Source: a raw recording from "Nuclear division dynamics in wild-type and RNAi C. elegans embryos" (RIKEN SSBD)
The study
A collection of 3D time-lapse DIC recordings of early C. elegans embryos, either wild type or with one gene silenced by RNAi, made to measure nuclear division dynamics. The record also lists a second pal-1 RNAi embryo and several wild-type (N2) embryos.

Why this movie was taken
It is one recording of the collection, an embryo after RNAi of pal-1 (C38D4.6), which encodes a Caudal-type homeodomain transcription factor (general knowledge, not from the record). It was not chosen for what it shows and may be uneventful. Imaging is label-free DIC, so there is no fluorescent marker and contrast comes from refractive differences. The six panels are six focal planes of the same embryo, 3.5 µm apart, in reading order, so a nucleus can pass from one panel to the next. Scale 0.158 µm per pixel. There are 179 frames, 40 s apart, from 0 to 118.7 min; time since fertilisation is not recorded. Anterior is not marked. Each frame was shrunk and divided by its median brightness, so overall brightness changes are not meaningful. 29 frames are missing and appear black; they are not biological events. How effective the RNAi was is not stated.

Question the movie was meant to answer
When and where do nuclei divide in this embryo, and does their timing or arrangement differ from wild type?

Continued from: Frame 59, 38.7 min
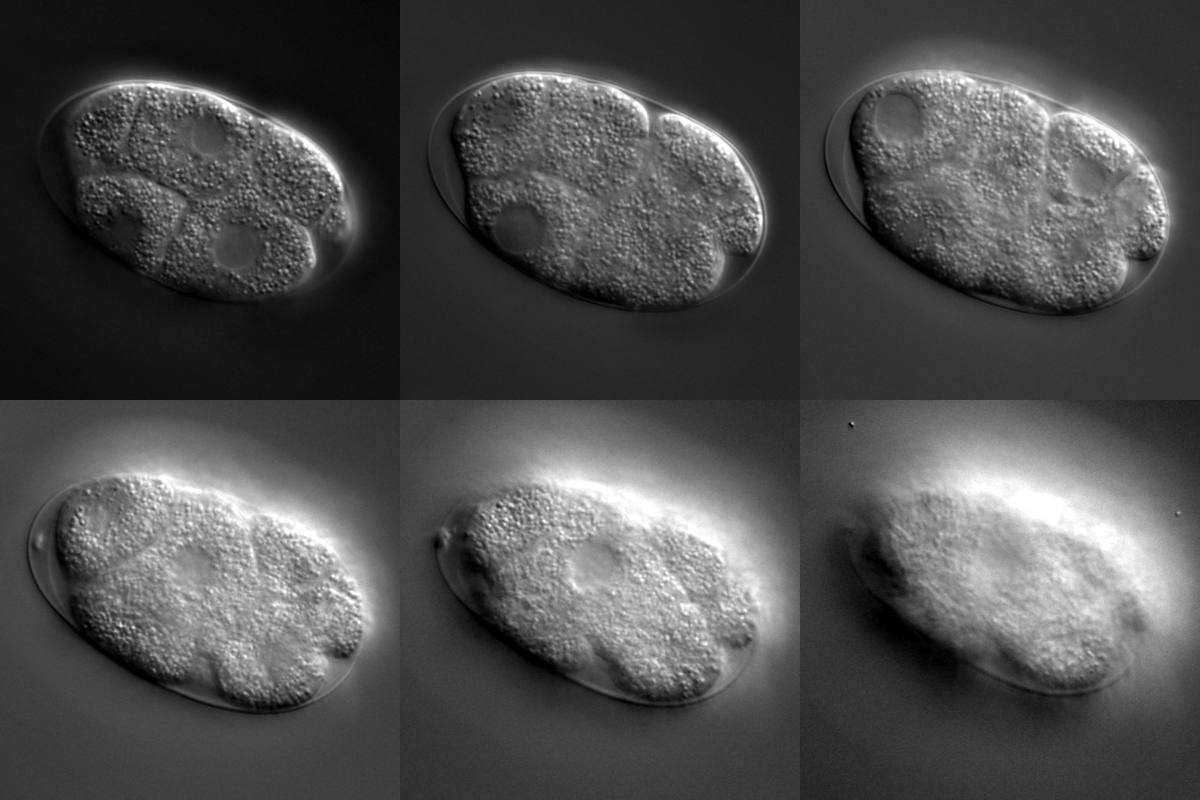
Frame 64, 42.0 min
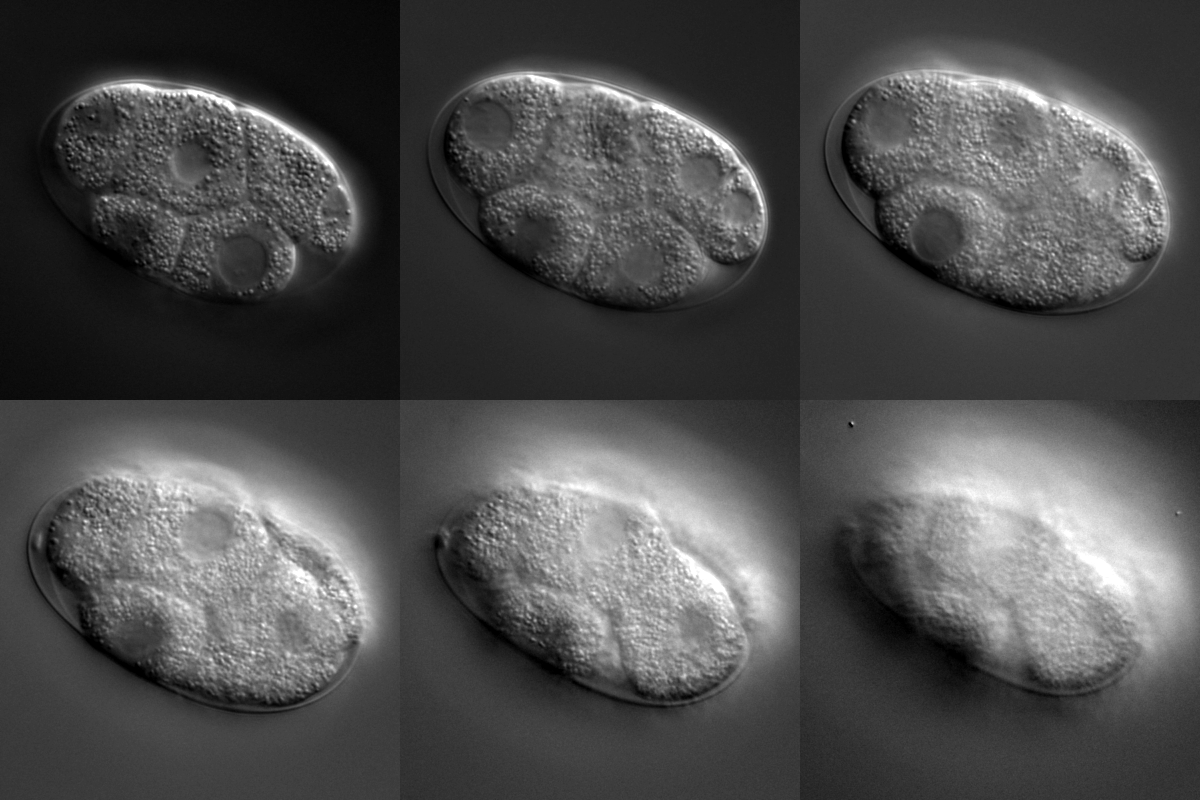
P2's division is complete and all eight cells are in interphase; no cell divides in this interval. P3 shows a nucleus from 40.0 min, and C's appears deeper on the dorsal side at the same time, so both daughters are refilling their nuclei. The AB, MS and E nuclei remain large and smooth-edged. The dorsal cleft in front of C flattens as C spreads against its AB neighbour.

The cells also turn together about the long axis. Dorsally, the ABar nucleus sinks from the second plane to the third. Ventrally, ABal's rises from the third to the second, E's does the same, and ABpl's rises from the fifth to the fourth along the ventral edge. The ventral side is thus turning toward the first plane, which is the right side if that plane is nearest the viewer. The small anterior body stays in the fifth plane, so the cells probably roll inside a still eggshell, perhaps through confinement or chiral cortical flow. The AB names still fit the four-cell geometry. Nothing yet tests PAL-1.

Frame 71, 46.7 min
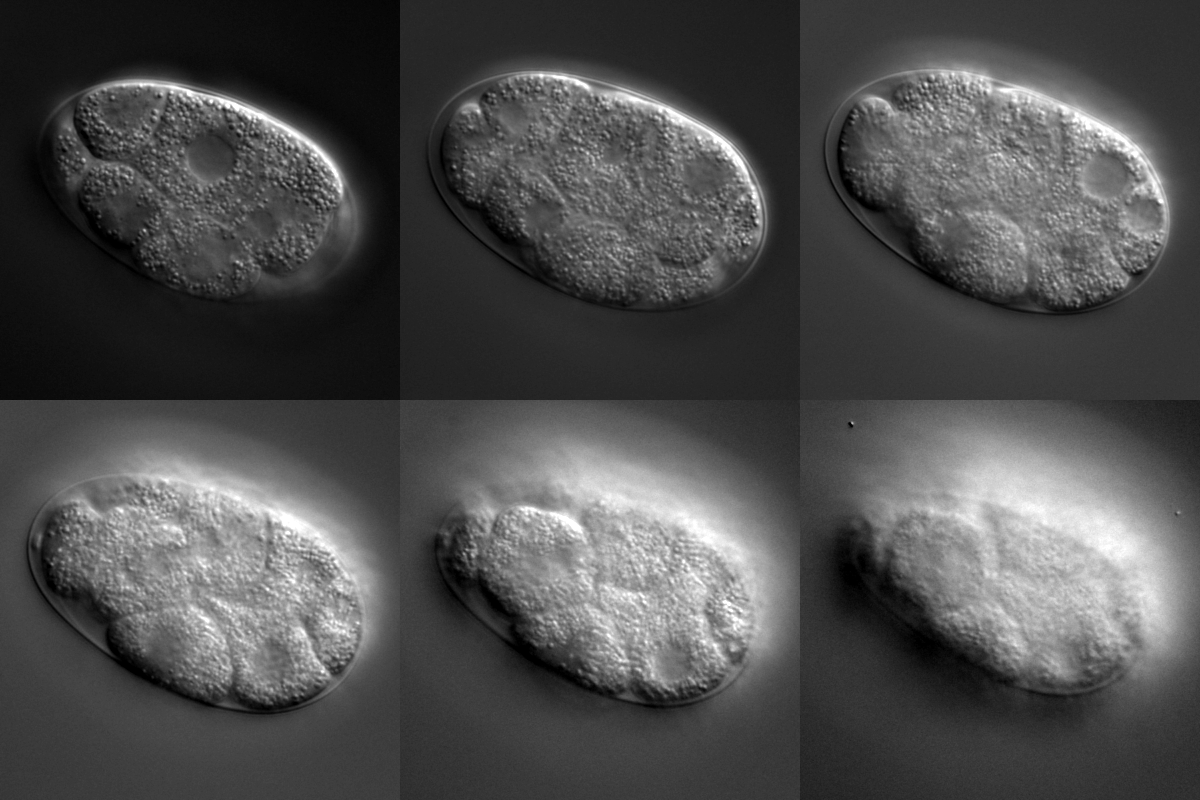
The four AB granddaughters are dividing almost together, taking the embryo toward twelve cells, while MS, E, C and P3 stay in interphase. AB nuclear outlines are still visible at 42.7 min; by 44.0 min they are blurring or shrinking, so envelope breakdown probably clusters around then. Clefts appear along the dorsal side by 45.3 min, and by 46.7 min rounded daughters bulge from the anterior and deep surfaces. Not every furrow is traceable, so eight AB cells is an inference. About 15 min separate this round from the last, and the near-synchrony fits wild type.

The MS, E, P3 and C nuclei keep sharp outlines, preserving the AB-first order. E and P3 sink from the second plane to the third and C's nucleus lies mainly in the fifth, probably pushed by rounding, elongating AB cells in a fixed eggshell. In wild type, MS now begins signalling through Notch to AB neighbours; contacts cannot show this. C remains undivided, leaving PAL-1 loss untested.

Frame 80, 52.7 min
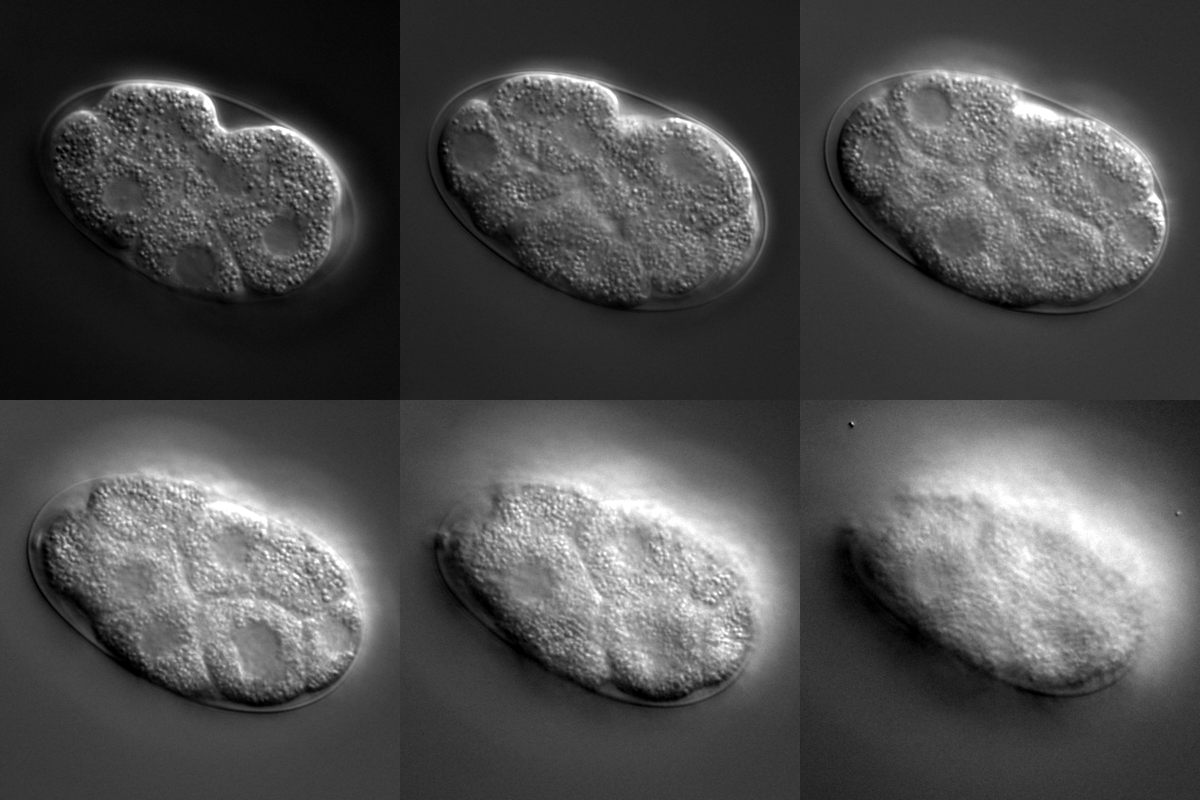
MS is dividing, completing its cycle about 18 min after EMS divided, while the AB daughters rebuild their nuclei. The large MS nucleus is sharp through 49.3 min and fading by 50.7 min. By 52.7 min a deep cleft cuts into the ventral surface where that nucleus had been, with a diffuse granule-poor zone beneath it. This is probably a cleavage furrow entering from the exposed side towards the spindle midzone; mitotic rounding could deepen the cleft, and complete closure is not visible. An anterior MS daughter seems to spread over a neighbouring AB cell, whose nucleus sinks to the third plane.

Eight AB nuclei can now be traced across the stack, enlarging since about 48 min, which supports the earlier count. E's nucleus, sharp at 50.7 min, has softened, perhaps nearing envelope breakdown; in wild type E follows MS closely. C's nucleus has swollen and risen to the fourth plane, and P3 also remains undivided. The order resembles wild type, and C still provides no test of PAL-1 loss.

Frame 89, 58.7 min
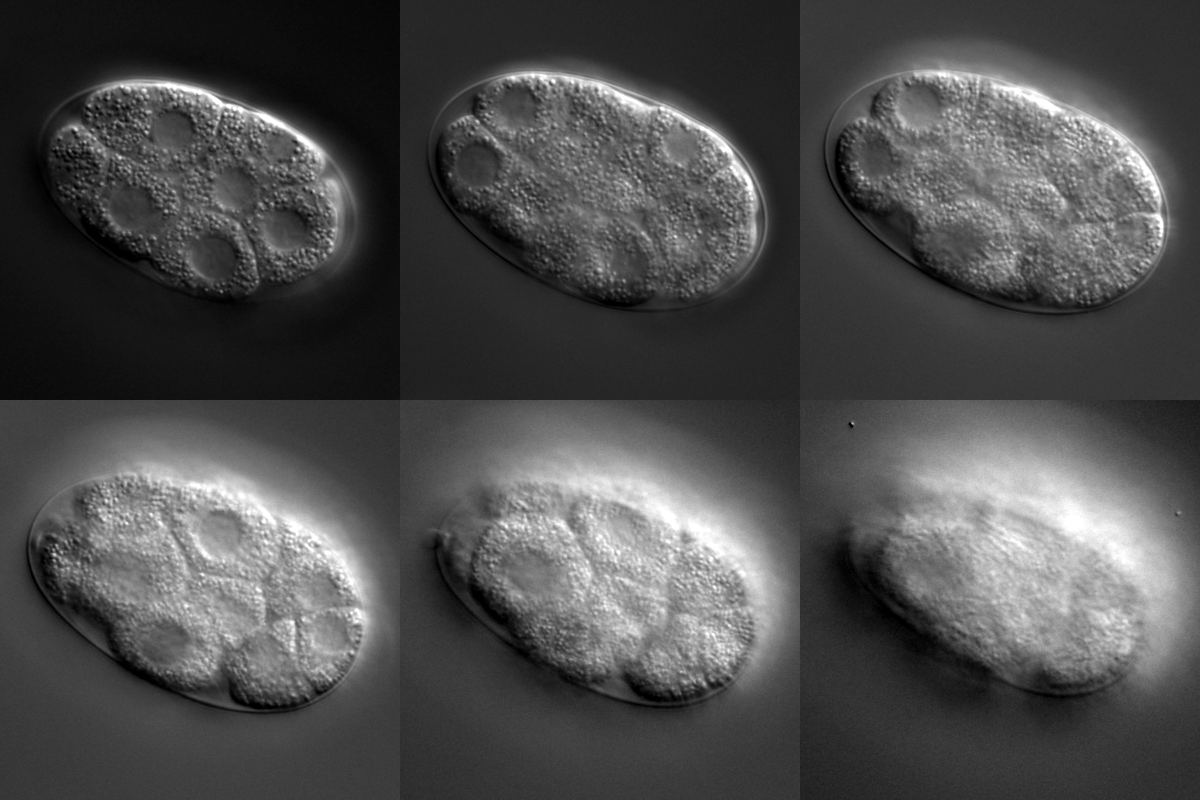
MS and E have finished dividing and C has now divided too, while the AB cells enlarge toward their next round. Two nuclei sharpen in the first plane by 56.0 min, on either side of the ventral furrow; these are the MS daughters, and the furrow flattens as they spread. A second notch cuts the posterior ventral side at 54.0 min, where E was softening. E's daughters then show nuclei, the anterior one (Ea) near the ventral surface in the second plane and the posterior one (Ep) in the third against P3, about 19 min after EMS divided.

C's large nucleus is distinct at 54.7 min, gives way to a stretched clear zone by 56.7 min, and a dorsal cleft deepens by 57.3 min. By 58.0 min a boundary crosses the former C cell and a nucleus is re-forming behind the cleft. C's cycle of about 19-20 min is close to wild type.

P3 appears undivided, preserving the expected order. A normal C division does not exclude PAL-1 loss, because fate can change without altering this cycle.

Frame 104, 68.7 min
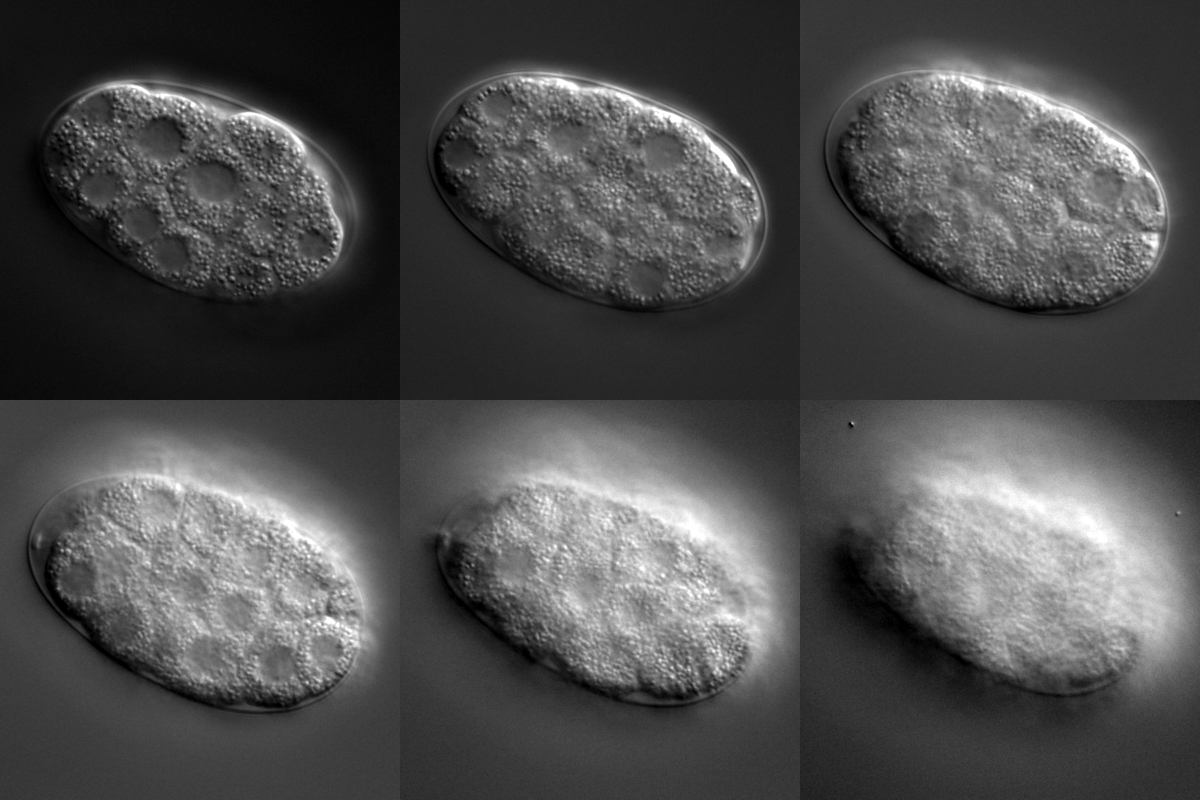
Most AB cells have completed another division round, probably taking the embryo from about 15 cells to around 24, though not every daughter can be traced. The large anterior and lateral AB nuclei stay sharp through 60.0 min, but many are gone or blurred by 62.0 min, fitting clustered envelope breakdown. Smaller nuclei reappear by 64-65 min and are numerous now. The gap since the last AB breakdown is about 18 min, against 15 before, so the cycle is lengthening while staying nearly synchronous, as in wild type.

The slower lineages keep their nuclei throughout: the two MS daughters in the middle of the first plane, Ea near the posterior ventral surface in the second, Ep behind it in the third, and two deep posterior-dorsal nuclei that are probably C's daughters. Ea and Ep staying large fits the long cell cycle of wild-type endoderm precursors (40-42 min against 22-24 for MS daughters, PMC4152275).

A posterior notch opens by 64.7 min where P3 lay, and a small cell then sits against Ep with another nucleus dorsal to it. P3 has probably divided into P4 and D, about 26 min after its birth. PAL-1 loss remains untested: D and C fates cannot be read here.

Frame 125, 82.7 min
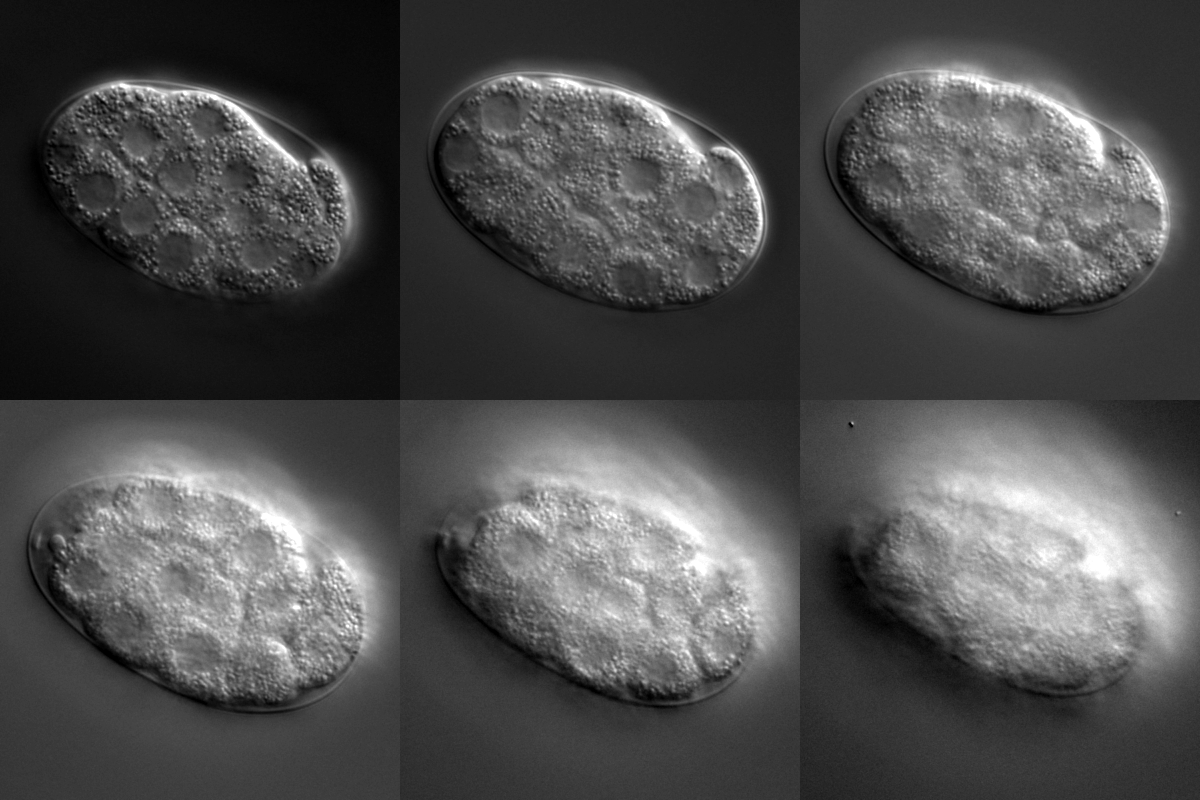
Gastrulation is probably beginning: Ea and Ep sink from the posterior ventral surface while the MS and C lineages divide around them. The MS daughters' nuclei stretch out from about 72 min, furrows cut in near 74 min, and smaller nuclei follow at 76.0 min, a cycle of about 20 min. The two deep nuclei assigned to C's daughters stay sharp to about 75 min and give way to smaller ones by 80.0 min, so C has probably divided again, about 21 min after its first division. Most shallow AB nuclei remain sharp.

From 77-78 min the posterior ventral surface flattens away from the eggshell and a groove deepens in front of a posterior lobe. Beneath it Ea, which had stayed near the surface, moves inward by about 4 µm between 74.7 and 82.7 min, without dividing. In wild type Ea and Ep ingress ventrally from the 26-cell stage, as apical myosin contracts and neighbouring cells extend over them (PMC3583717). Place, stage and cell identity fit here, though no myosin is visible. A second pal-1 RNAi embryo does the same at the same age. The start of ingression therefore looks normal and is no sign of PAL-1 loss.

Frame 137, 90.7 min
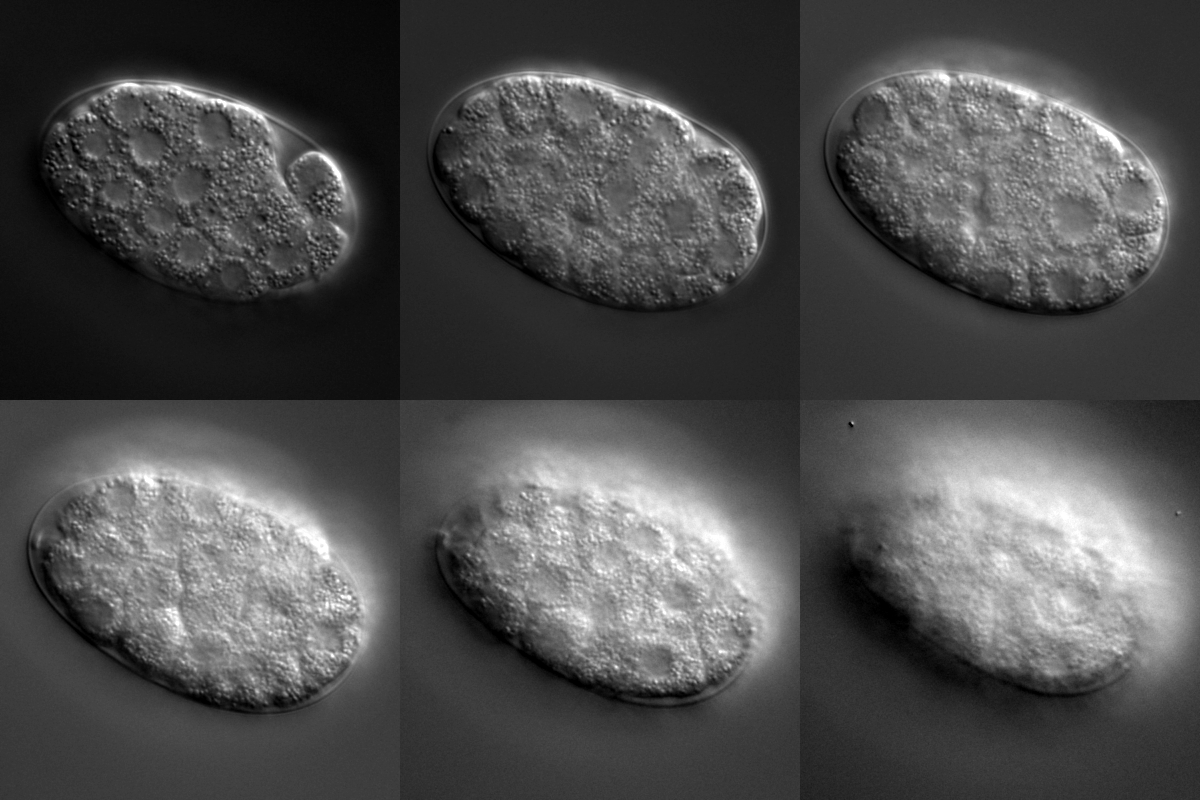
Most AB cells have gone through another division round, probably reaching about 32 AB cells, while the endoderm precursors move deeper. Many AB nuclei are still large at 82.7-84.0 min and blurred by 85.4-86.7 min, as the surface becomes scalloped by rounding cells and furrows; smaller nuclei are numerous by 90.7 min. About 24 min separate this breakdown from the last, against 18 before. Three wild-type embryos of the collection show 23-25 min for the same interval.

Ea's large nucleus, in the second plane, continues inward and has moved about 8 µm from its starting depth by 88.7 min. By 90.0 min it has become a diffuse clear zone, so Ea has probably entered mitosis about 36 min after its birth. Ep's nucleus is still sharp, deeper in the third plane.

The groove has shallowed in deeper planes while deepening in the first, where a rounded, nucleated posterior cell hooks over its rim. In wild type, P4 and the D daughter Da join AB cells in extending over the ingressing endoderm after the AB mitosis (PMC3583717), so this is probably P4 or a D-lineage cell helping to close the surface. A second notch beside it after 88.0 min may mark a posterior division. Nothing here requires PAL-1 loss.

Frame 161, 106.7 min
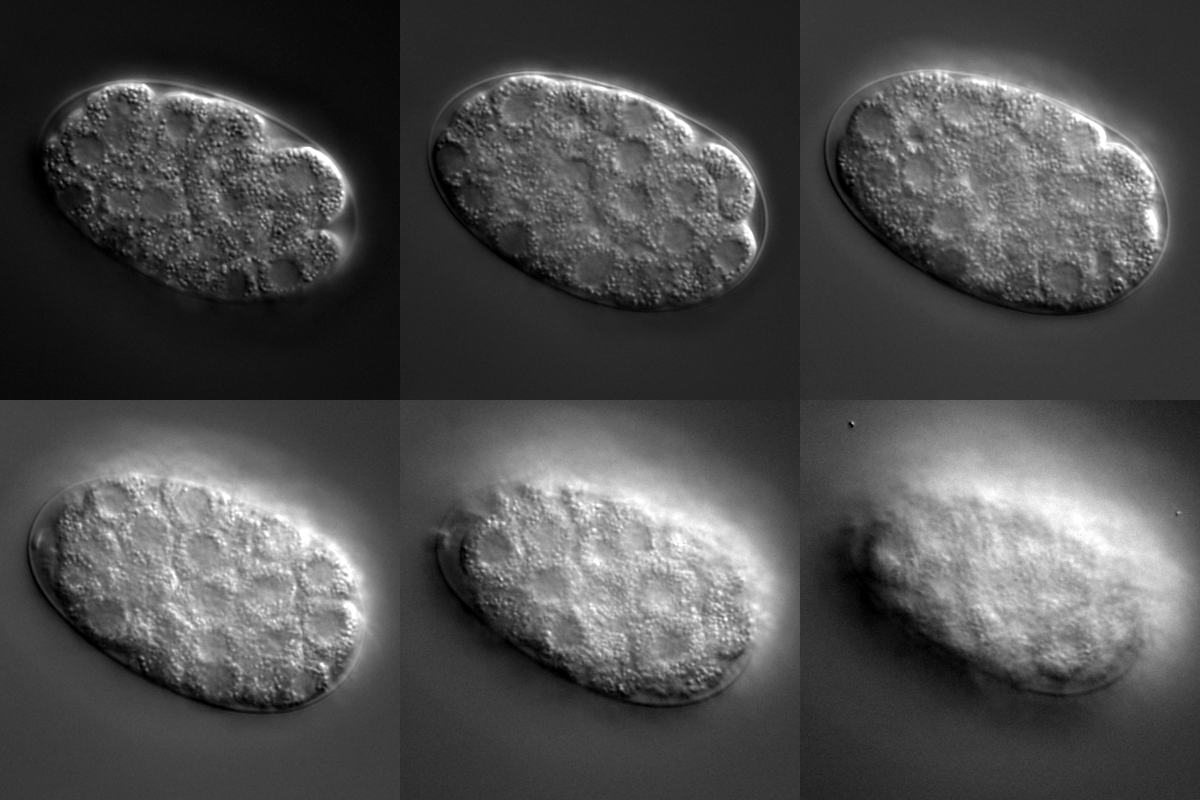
Most AB cells appear to be in a long interphase, while the internalised endoderm and the MS lineage divide. Large AB nuclei fill the deeper planes by 106.7 min, and no near-synchronous breakdown has occurred since about 86 min. Ep's nucleus stays sharp through 92.0 min; afterwards smaller nuclei lie in the interior and two sit side by side in the mid-body by 106.7 min, so Ea and Ep have probably both divided inside. Division about 36-40 min after their birth is close to the 40-42 min of wild type (PMC4152275), although their daughters cannot be traced individually.

In the mid-body of the first plane, nuclei are distinct through 96.0 min, become elongated granule-poor zones at 97-99 min, and furrows cut the ventral surface at 99-101 min. These are probably MS descendants, about 25 min after their last round.

The hooked posterior cell spreads back against its neighbours by 96.0 min, closing the ventral groove, as expected once the endoderm is covered. A nucleated posterior cell, perhaps the same one, bulges again by 102 min. Adhesion recovers in between, so permanent detachment is unlikely, and a visible nucleus rules out mitotic rounding alone; changing cortical tension or further ingression could contribute. Whether PAL-1 loss plays any part is untested.

